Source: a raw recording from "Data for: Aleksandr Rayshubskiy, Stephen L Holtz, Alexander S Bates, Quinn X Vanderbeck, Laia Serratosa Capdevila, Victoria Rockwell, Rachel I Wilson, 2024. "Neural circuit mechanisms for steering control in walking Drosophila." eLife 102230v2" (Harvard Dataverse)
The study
The authors study neural circuits for steering in walking Drosophila. This deposit holds 177 two-photon imaging trials of the central complex, from four experimental and four control flies.

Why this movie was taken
It is one control trial of many, not chosen for its content. Labels suggest GCaMP6f in E-PG compass neurons (60D05) and a P2X2 (ATP-gated channel) transgene without the P-EN1 driver; experimental flies would have P2X2 in P-EN1. The fly is alive, inferred tethered on a ball; walking is not shown. Top: green, inferred GCaMP6f (brighter when calcium rises); magenta, red detector, source unknown. Bottom: green dF/F of the same field, black-red-yellow-white for 0 to 2.5, relative to each pixel's 20th percentile. 250 frames, 0.2421 s each, 0 to 60.5 s. Inferred pump puffs (presumably ATP; dose and site unrecorded) at 0.1, 13.8, 19.2, 26.2, 35.7, 41.4, 52.9, 57.4 s. Each frame averages 3 volumes of 16 planes, so depths overlap. Smoothed, no motion correction: brain movement can change dF/F, and dim mottling may be noise. Neuropil, orientation and scale are not given.

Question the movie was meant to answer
Without the P-EN1 driver, where and when does the green signal change, if at all, and does any change relate to the puff times?

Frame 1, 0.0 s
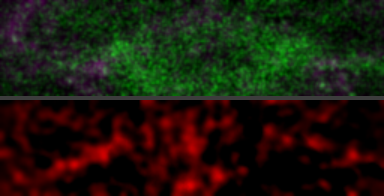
E-PG neurons are the fly's compass cells. From other work, each takes input in a wedge of the ellipsoid body and sends axons to the protocerebral bridge and gall, and excitatory feedback, partly through P-EN neurons, with broad inhibition confines their activity to one bump that tracks heading (PMC5440168). P-EN1 neurons, biased by turning signals, push that bump around. The fly genome has no P2X-like gene of its own (PMC2633282), so ATP should depolarise only cells expressing the P2X2 transgene. With no P-EN1 driver here, a puff should not push the bump through P-EN1; any time-locked response would point to leaky expression, other native purine signalling, pressure or movement. The fly's own turning can still move the bump, so a change near one puff proves little.

At the start, the E-PG processes show diffuse GCaMP6f signal with two broader, brighter regions flanking a darker centre, most likely the two sides of the ellipsoid body ring, with part of its rim cut off by the field edge. Raw brightness mixes expression with calcium. The dF/F shows only scattered, modest elevations, the clearest being an oblique streak on one side and patches near the middle, with no compact bump. The compass is therefore weakly active or hard to resolve. The first puff falls at about this frame, so this is not a secure pre-puff baseline.

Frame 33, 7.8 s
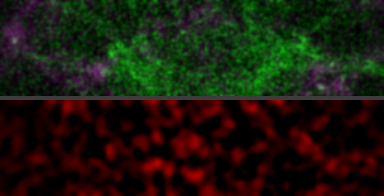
E-PG neurons now show strong, confined activity, making a resting compass network a better reading than a silent one. After little change through 2.7 s, a compact calcium rise appears within half a second, by 3.6-3.9 s, between the two brighter regions, at the neuropil margin cut off by the field edge. It then slides through the midline at about 4.4 s to the other side by 4.9 s, the first site dimming behind it. From there it fades in place until about 6.3 s. A weak, diffuse rise in the first-side arbor at 6.6-7.0 s is gone by 7.8 s. A thin process lights up on the first side at 3.9 s and one on the opposite side at 5.1 s, probably neurites of the active cells.

The midline positions in between fit one bump passing along neighbouring E-PG groups better than two separate bursts, probably as the fly turned. Movement is unlikely because the red-detector landmarks stay nearly in place. The rise begins more than 3 s after the first puff, with no later puff yet, which argues against a prompt ATP response, though a delayed effect cannot be excluded.

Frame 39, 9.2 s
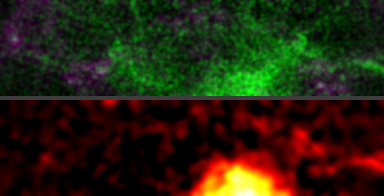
E-PG neurons are building a second strong, local calcium rise, again without a puff to drive it: the first puff was about 9 s ago and the next comes at 13.8 s. A faint rise appears along the cut-off neuropil margin at 8.0-8.3 s, settles just past the midline by 8.5 s, then climbs steeply through 9.0 s to a dF/F of about 2 at 9.2 s. This is the side where the first bump ended and faded, and the process on that side brightens again, strengthening the idea that it belongs to the active cells.

Once settled, the activity mostly grows and spreads in place. This could be recurrent excitation rebuilding a weakened bump, perhaps as the fly starts walking, or a bump moving in from beyond the field edge. The opposite arbor stays low, as inhibition between E-PG groups would predict, though inhibition itself is not visible. The red-detector landmarks barely move, so brain motion is an unlikely cause.

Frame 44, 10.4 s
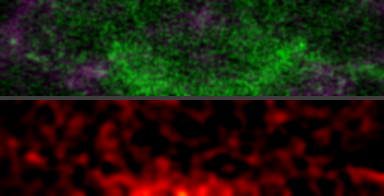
The E-PG activity is now weakening and shifting back across the midline, so the second rise was a short episode rather than a stable heading signal. The calcium rise stays strong to 9.7 s while shrinking slightly, then drops to roughly half by 10.0 s, about as fast as GCaMP6f can report reduced firing. As it drops, a weak patch appears on the first side; by 10.2 s the two merge into a broad band, and by 10.4 s the remainder lies mostly on the first side.

This is the reverse of the 3.9-5.1 s shift, as expected if the fly turned the other way, though one group fading while its neighbour rises would look similar. Part of the bump may also leave at the field edge. An oblique process bordering the active arbor lights up at 9.5-9.7 s and fades by 10.4 s, outlasting the arbor's peak, probably a neurite of the same cells. No puff falls here, so this is ongoing compass activity.

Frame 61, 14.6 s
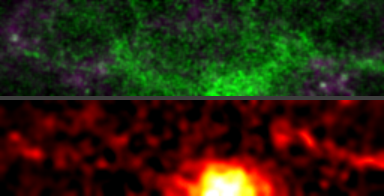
The E-PG neurons now produce their strongest local calcium rise so far, and for the first time it follows a puff closely. Before that, the first-side arbor carried weaker activity that came and went: still raised at 11.2 s, near baseline at 11.9 s, back as a broad patch at 12.6-13.1 s, then declining from 13.4 s and gone at 13.8 s, when the puff falls. A small rise appears at the midline at 14.1 s, is already strong at 14.3 s, and by 14.6 s has slid just past the midline to near the top of the dF/F scale, with the process on that side lit again.

The onset, about 0.3-0.5 s after the puff, fits a puff effect through leaky P2X2, native purine signalling, or a pressure cue that makes the fly move. The rise at 9.2 s built more slowly, over about 1.2 s, but the one at 3.4-3.9 s was as abrupt with no recent puff, so the compass's own dynamics could explain this one too. The rise is confined to one place rather than spread across the E-PG arbors, which argues against general depolarisation. Red-detector landmarks hold nearly still, so movement is an unlikely source.

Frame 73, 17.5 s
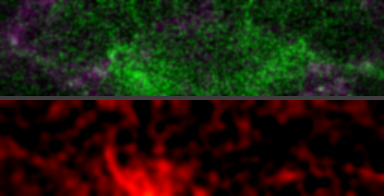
The E-PG network holds its bump for about two seconds, then activity switches to the first side. The calcium rise past the midline stays near the top of the dF/F scale to 15.6 s and drifts slightly away from the midline. It weakens at 16.0 s, partly recovers at 16.5 s, and is a weak, broad band by 17.0 s. By 17.5 s that side is near baseline and the first-side arbor carries a moderate rise.

The slow drift followed by a quick handover within about a second suggests small heading changes and then a larger turn, although one group could simply fade as another is recruited. The oblique process lasts until 17.0 s, then a curved one lights beside the newly active arbor, strengthening the idea that each belongs to its own side's cells.

This post-puff episode is longer than the one at 9.2 s, but the handover comes over 3 s after the puff and resembles the 10.4 s shift, so ongoing compass dynamics remain sufficient.

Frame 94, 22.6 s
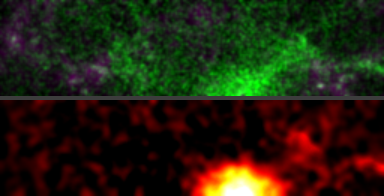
The E-PG network briefly loses its first-side activity, regains it, then passes it across the midline into a strong bump on the far side. The first-side arbor stays moderately raised, with some fluctuation, through the puff at 19.2 s and is near baseline by 19.9 s. About half a second later weak activity returns, spanning the first side and the midline at 20.4-21.4 s and shrinking toward the midline by 21.6 s. It becomes a strong rise just past the midline by 21.9 s and reaches the top of the dF/F scale by 22.6-22.8 s, slightly farther from the midline. The process and outer arbor on that side brighten too, suggesting calcium rises along the same cells.

The sequence fits a weak bump crossing the midline and strengthening through recurrent excitation, perhaps as the fly turns, though activity could also enter from beyond the edge.

The fade follows the puff, but similar fades occurred without one. The strong rise comes over 2 s after this puff, against under 1 s after the 13.8 s puff, which weakens the case for a fixed, prompt ATP response.

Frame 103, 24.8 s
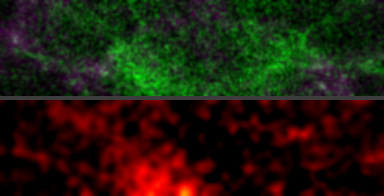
The E-PG bump now travels back across the midline, slowly enough for its intermediate positions to be followed. The calcium rise past the midline peaks at 22.8 s and weakens by 23.3 s. It then shifts toward the midline while still fairly compact through 24.1 s, becomes a weaker, broad band spanning it at 24.3-24.5 s, and by 24.8 s lies as a moderate, diffuse rise in the first-side arbor. Successive E-PG groups therefore seem to be recruited in order, over about 2 s, as expected if the fly turned slowly and then faster, although temporal smoothing and one group fading as its neighbour rises could mimic the last step.

The oblique process stays bright from 22.8 to 23.6 s, outlasting the arbor's peak, and has largely faded by 24.8 s. This again links it to the cells of its own side.

The shift begins about 4 s after the last puff and precedes the next, so it is best read as ongoing compass activity.

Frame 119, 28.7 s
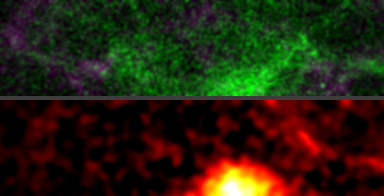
The E-PG network again dims and regains its first-side activity, then carries it across the midline into a strong bump. The first-side arbor stays moderately active through 26.0 s, drops at about the 26.2 s puff and is near baseline by 26.5 s, then returns at 27.0-27.5 s to about half of its former level. It fades by 27.9 s, but a small rise sits at the midline by 28.2 s, just past it at 28.4 s, and reaches the top of the dF/F scale by 28.7-28.9 s, when the oblique process on that side lights up. The midline step favours a weak bump crossing and strengthening, though a new group could have been recruited or part of the bump could have passed outside the field.

This closely resembles the 19.2 s puff: a fade within a second, a partial return, then a strong rise over 2 s after the puff. That repeat makes an indirect puff effect, perhaps through the fly turning, more plausible than I suggested at 22.6 s. However, a similar quiet period and rise occurred at 7.8-9.2 s without a puff, so chance remains possible.

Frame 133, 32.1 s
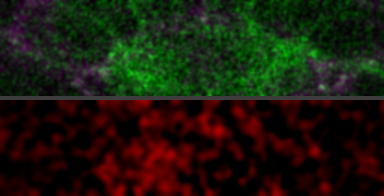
The E-PG network's activity spreads into a new part of the same-side arbor, then collapses. The strong bump past the midline holds through 29.6 s, drops to a moderate rise by 29.9 s, and weak activity extends through the arbor toward the oblique process. At 30.1-30.4 s a second compact calcium rise appears deeper in that arbor, away from the cut-off margin, while the margin site stays moderately active. The deep rise has halved by 30.9 s, whereas the margin holds its moderate level until about 31.1 s; both are near baseline by 31.6 s, and at 32.1 s only a faint, diffuse rise remains in the first-side arbor.

The new peak may mean the bump moved briefly to a neighbouring E-PG group farther round the ring, with the margin group staying active or slow GCaMP6f decay leaving it visible. Alternatively, overlapping depths may show another branch of the same cells. Red-detector landmarks shift too little to explain it.

This begins over 3 s after the last puff and ends before the next, so neither the new peak nor the collapse suggests a prompt puff response.

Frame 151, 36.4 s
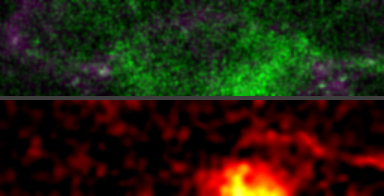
The E-PG network idles at low activity for about 3.5 s, then rapidly concentrates it into a strong bump past the midline. Weak activity occupies the first-side arbor and its thin process at 32.8 s, spans the cut-off margin at 34.3 s, returns mainly to the first side at 35.0 s, and spans the midline again at 35.7 s, when the puff falls. A compact calcium rise is already clear past the midline at 36.2 s and reaches a dF/F of roughly 2 at 36.4 s, both processes on that side light up, and the first-side arbor is near baseline, as mutual inhibition would predict.

This onset, within about half a second, matches the 13.8 s puff, and all four puffs from 13.8 s on have preceded a rise near this site within about 3 s. The variable delay I used against a puff effect could reflect where activity stood beforehand: weak before the fast rises, established on the first side before the slow ones. Pressure-evoked turning is one possible cause. However, the midline band was already growing before the puff, and the unprompted 9.2 s rise still allows coincidence.

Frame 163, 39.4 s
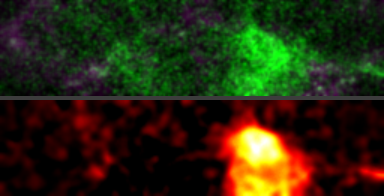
The E-PG network lets its margin bump fade, goes quiet, then ignites the same-side arbor from near baseline within half a second. The calcium rise at the cut-off margin holds through 37.4 s, weakens by 37.9 s and is nearly gone by 38.6-38.9 s. At 39.1 s the whole arbor is raised at once, most at the deeper site first seen at 30.4 s, and by 39.4 s activity fills it from margin to deep site, which now reaches the top of the dF/F scale, and the outer process relights.

The deep site is in the lead from the first frame, so this looks more like abrupt recruitment, perhaps through recurrent excitation as the fly moves, than a bump sliding up from the margin. Activity from beyond the field could also have entered. Red-detector landmarks shift slightly, too little to explain so large a local rise.

The ignition comes 3.7 s after the last puff and 2 s before the next. Such bursts thus arise without a prompt trigger, which weakens the puff link I favoured at 36.4 s.

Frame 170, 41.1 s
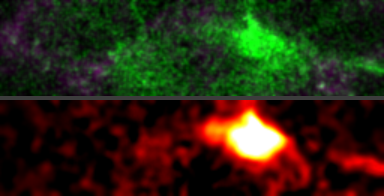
The E-PG network now condenses its broad burst into one compact bump at the deeper site, away from the cut-off margin. Calcium there passes the top of the dF/F scale by 39.6 s, while the margin and outer flank stay strongly active through 39.8 s. Those regions drop sharply by 40.3 s, but the deep site stays saturated to 41.1 s, with a weaker extension toward the midline from 40.8 s.

This fits one E-PG group winning through recurrent excitation while inhibition silences its neighbours, or a bump moving from margin to deep arbor as the fly turns. The deep site stays active without the margin, so the separate-group reading from 30.4 s gains over two branches of the same cells. The outer process remains lit throughout, and a thin process leaving the deep site brightens, probably neurites of active cells.

No puff falls here, so the bump is sustained without one, giving a strong baseline for the 41.4 s puff.

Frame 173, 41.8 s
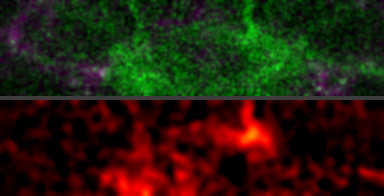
The E-PG network gives up its deep-site bump as activity builds in the first-side arbor at the cut-off margin. Calcium at the deep site has already shrunk at 41.3 s, keeps falling through 41.5 s, and is only moderate by 41.8 s, a speed consistent with those cells largely ceasing to fire while GCaMP6f decays. The first-side rise is faint at 41.3 s and moderate by 41.5-41.8 s. The thin process leaving the deep site fades more slowly than the arbor, supporting its link to the same cells.

The activity that reached from the deep site toward the midline persists weakly here, along the side of the ring away from the cut-off margin. That leaves three readings: a bump carried around that side as the fly turns, dim in between; competition through mutual inhibition; or a rapid turn. No compact bump is seen crossing, so I cannot choose.

The 41.4 s puff falls within this interval, and fades also followed the 19.2 and 26.2 s puffs. Here, however, the decline begins by about the puff time itself, and smoothing blurs the order. Since similar handovers occurred without puffs, I would not credit this one to ATP.

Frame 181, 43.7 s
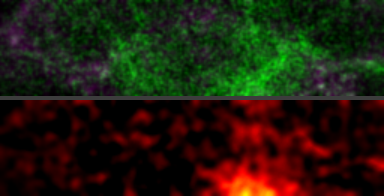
The E-PG network passes through about a second of weak, divided activity, then concentrates it into a bump at the cut-off margin past the midline. The first-side arbor stays only moderately active at 42.0 s, spreads and weakens by 42.5 s, and is near baseline by 43.0 s. Weak activity meanwhile persists around the deep site, so the handover I described at 41.8 s was incomplete. A margin rise appears at 43.0 s, joins the deep site in a broad patch at 43.5 s, then concentrates at the margin by 43.7 s as the deep site weakens.

This looks like two weakly active E-PG groups competing until recurrent excitation favours a third, probably as heading input changes, though activity could also have entered from beyond the edge.

The margin rise 1.6-2.3 s after the 41.4 s puff repeats the fade-then-rise sequence of the 19.2 and 26.2 s puffs, keeping an indirect effect possible. The unprompted bursts at 9.2 and 39.4 s still make coincidence credible.

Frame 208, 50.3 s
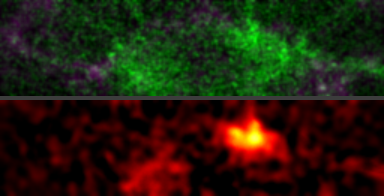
The E-PG network twice moves its activity from the cut-off margin to the deeper site, with a quiet spell between. The margin rise lasts only until about 44.2 s; by 44.7 s it is low and the deep site carries a weaker rise, which fades to diffuse, near-baseline signal by 47.1 s. After only a faint deep-site rise at 48.1 s, both sites light together at 48.4 s. The margin then saturates at 49.1 s with weaker calcium across the arbor, and falls as the deep site peaks at 49.6-49.9 s. By 50.3 s the margin is low and a compact bump occupies the deep site.

As at 39.4-41.1 s, the two sites start together and the margin fades first, suggesting that they belong to neighbouring E-PG groups along the ring, perhaps visited in sequence during similar turns. A moderate first-side rise also appears at 50.3 s, possibly the start of a handover like that at 41.8 s, with inhibition not yet suppressing either group.

The large burst begins about 7 s after the last puff and before the next, so strong E-PG activity again needs no prompt ATP trigger.

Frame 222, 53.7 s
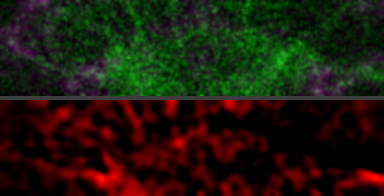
The E-PG network lets its deep-site bump fade while the first side keeps only weak activity, so the handover suggested at 50.3 s happens without a strong new bump. Calcium at the deep site falls from near the top of the dF/F scale to moderate by 50.8 s, while the first-side arbor stays about as active. Both are weak by 51.5 s. The deep site then sinks toward baseline, but the first-side arbor recovers to a modest, broad rise by 53.0 s. Neither group apparently had enough recurrent or heading-related drive to sustain a strong bump, perhaps because the fly stopped walking, though part of the bump could have left the field.

The 52.9 s puff therefore reaches a weakly active network, and the first-side signal then declines: by 53.7 s only a modest rise remains on its outer flank. The red-detector landmarks shift briefly just after this puff, so slight movement may contribute to that and to the flicker of the far outer process on the other side. The 13.8 and 35.7 s puffs were followed by strong rises within this time, so weak starting activity does not guarantee a fast response, as I proposed at 36.4 s. A later rise remains possible.

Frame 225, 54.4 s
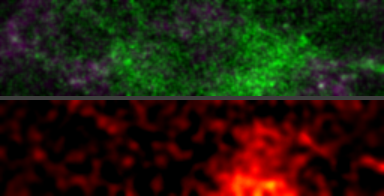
The E-PG network leaves its weak spell by recruiting the arbor past the midline, so the later rise I left open at 53.7 s does arrive. The modest first-side signal weakens by 53.9 s. A weak, broad calcium rise spreads through the opposite arbor at 54.2 s, then strengthens most at the cut-off margin by 54.4 s, reaching a dF/F of roughly 1.5. Recurrent excitation could be sharpening weak, distributed activity into a bump, perhaps as the fly starts moving, though activity entering from beyond the edge would look similar. The oblique process brightens faintly, consistent with its link to this side's cells.

The rise appears about 1.3-1.5 s after the puff. Every puff except the first has now preceded a rise near this site within about 3 s. Rises here recur every 5 s or so, giving any one such window roughly an even chance of catching one; six in a row is more than I would expect, so an indirect effect, such as pressure-evoked turning, remains plausible. However, I chose that window after seeing the responses, which makes the run less telling than it looks.

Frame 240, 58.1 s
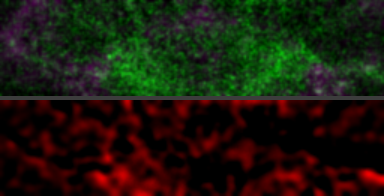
The E-PG network carries its activity from the cut-off margin into the deeper arbor, then lets it dwindle toward the first side. Calcium at the margin peaks at 54.9 s, with the whole arbor raised. By 55.6 s the margin is weak and a compact bump lies mainly at the deep site, where it peaks at about 55.9 s; by 56.4 s it has narrowed and faded, with the thin process leaving that site lit again. A weak arc then reaches from the deep site across the midline at 56.9 s, and a faint, diffuse rise lies in the first-side arbor by 57.3 s.

This repeats the margin-then-deep order of 29.2-30.4 and 49.1-50.3 s, here with a full second between the two peaks. The arc, though close to noise, hints that neighbouring E-PG groups form a curved path around a quieter centre, as in the ellipsoid body ring, so some earlier abrupt handovers may have taken this deeper route.

The 57.4 s puff meets a weak network, and at 58.1 s only low activity shows along both margins and in the outer process: no prompt, strong response.

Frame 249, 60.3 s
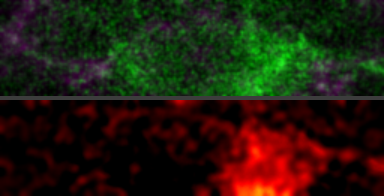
The E-PG network ends its quiet spell by shifting activity from the first side to the arbor past the midline. A diffuse calcium rise in the first-side arbor at 58.8 s, with a weak arc near the opposite deep site, fades by 59.3-59.5 s. The opposite arbor is broadly raised by 59.5 s, then strongest at the cut-off margin from 59.8 s, at a dF/F of roughly 1.0-1.5. By 60.3 s the first side is near baseline while activity fills the other arbor and the oblique process begins to brighten. Recurrent excitation and inhibition between groups could sharpen weak activity this way, perhaps during a turn.

The margin rise comes about 2 s after the 57.4 s puff, so all seven puffs after the first preceded one within about 3 s, where chance would predict about four. Yet latencies vary from under 0.5 s to over 2 s, similar bursts at 9.2, 39.4 and 49.1 s had no recent puff, and in two other trials of this same fly rises follow puffs no more often than chance. This trial therefore shows local, shifting compass activity without general depolarisation, and the run of matches here is more likely coincidence than a response, though an indirect effect cannot be excluded without walking data.

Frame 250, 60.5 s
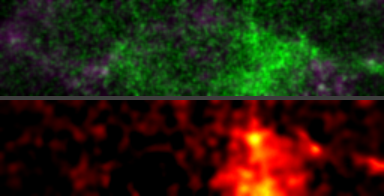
The E-PG network is still strengthening its burst past the midline as the movie ends, now recruiting the deeper arbor as well as the cut-off margin. Within one frame, calcium near the deep site climbs from a dF/F of roughly 1 to nearly 2. The margin stays as high or slightly higher, and the oblique and outer processes brighten on the same side. The first side remains near baseline, consistent with inhibition between groups. Red-detector landmarks barely move, so brain motion is an unlikely cause, although the small deep peak rests on the final frame, where smoothing has no later data to steady it.

This could begin another margin-to-deep shift like those from 29.9, 49.1 and 54.9 s, but the margin has not faded, so joint activation of neighbouring groups, as at 39.4 and 48.4 s, fits equally well. The spread comes 3.1 s after the last puff and resembles the bursts without recent puffs, so it adds no evidence for a prompt ATP effect.

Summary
E-PG neurons are compass cells. From other work, excitatory feedback and broad inhibition confine their activity to one bump, which P-EN input moves as the fly turns (PMC5440168). Here GCaMP6f shows that activity moving around what looks like the ellipsoid body ring, part of it cut off by the field, with quiet spells between.

A first bump crossed the midline at 3.6-4.9 s and faded by 6.6 s. A strong burst past the midline followed at 9.2 s and shifted back by 10.4 s. Similar bursts peaked near 15, 22.8, 28.9 and 37 s; the first two ended with the bump passing back to the first side (17.5, 24.8 s), and weak first-side activity crossed the midline before those at 22.8 and 28.9 s. From 30.4 s a deeper site joined in. The margin peaked before it at 29.2-30.4, 49.1-49.9 and 54.9-55.9 s; at 39.4 s both lit together and the margin faded first. As the movie ended at 60.5 s, both sites were active. Usually one side dominated, as competition through inhibition predicts, though 50.3 s shows two active groups. Turning could drive the shifts, but walking is not shown.

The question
Largely answered for this fly. The green signal changes strongly and locally: at the margin and deep site past the midline, and usually more weakly on the first side (17.5, 25.5, 41.8, 50.3 s). No puff is followed by general depolarisation. All seven puffs after the first preceded a margin rise within 3 s, where chance predicts about four, but latencies ran from under 0.5 s (13.8, 35.7 s) to about 2 s or more (19.2, 26.2, 57.4 s), I chose that window afterwards, and bursts at 9.2, 39.4 and 49.1 s had no recent puff. In two other trials of the same fly, 3 of 8 and 2 of 7 puffs were followed this way, about chance. By contrast, in two trials of one fly with P2X2 in P-EN1, all 12 puffs were followed by a large rise beginning within about 0.5 s at one fixed place. This control trial shows no such locked response, so a prompt, fixed ATP effect is unsupported; an indirect effect, such as pressure-evoked turning, is not excluded.

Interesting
1. E-PG activity repeatedly weakens and re-forms (7.8-9.2, 19.9-20.4, 38.6-39.4 s). Bump amplitude is known to vary with the fly's angular velocity (PMC5440168), so pauses in turning could explain this. I am confident of the local collapses, but not that the whole bump vanished, because the field cuts off the neuropil. Imaging the whole ring with ball tracking would test this.

2. Activity often follows a path: first side, midline, margin, then deep site, with weak arcs at 41-42 and 56.9 s suggesting a return along the far side of the ring. This fits one bump moving through neighbouring E-PG groups. I am confident of the midline crossings and of the margin-then-deep peaks, but unsure of the faint arcs. Depth-resolved imaging and comparison with heading would help.

3. The arbor past the midline usually reaches higher dF/F than the first side, which was strongly active only in the first bump (3.9 s, dF/F about 1.2 averaged over the arbor) and otherwise stayed below about 0.8. This could mean preferred headings, unequal expression or sampling, or a higher baseline on the first side. I am confident of the difference here, but not of its cause. Rotating a visual cue through all headings, with baseline correction and more flies, would separate these.

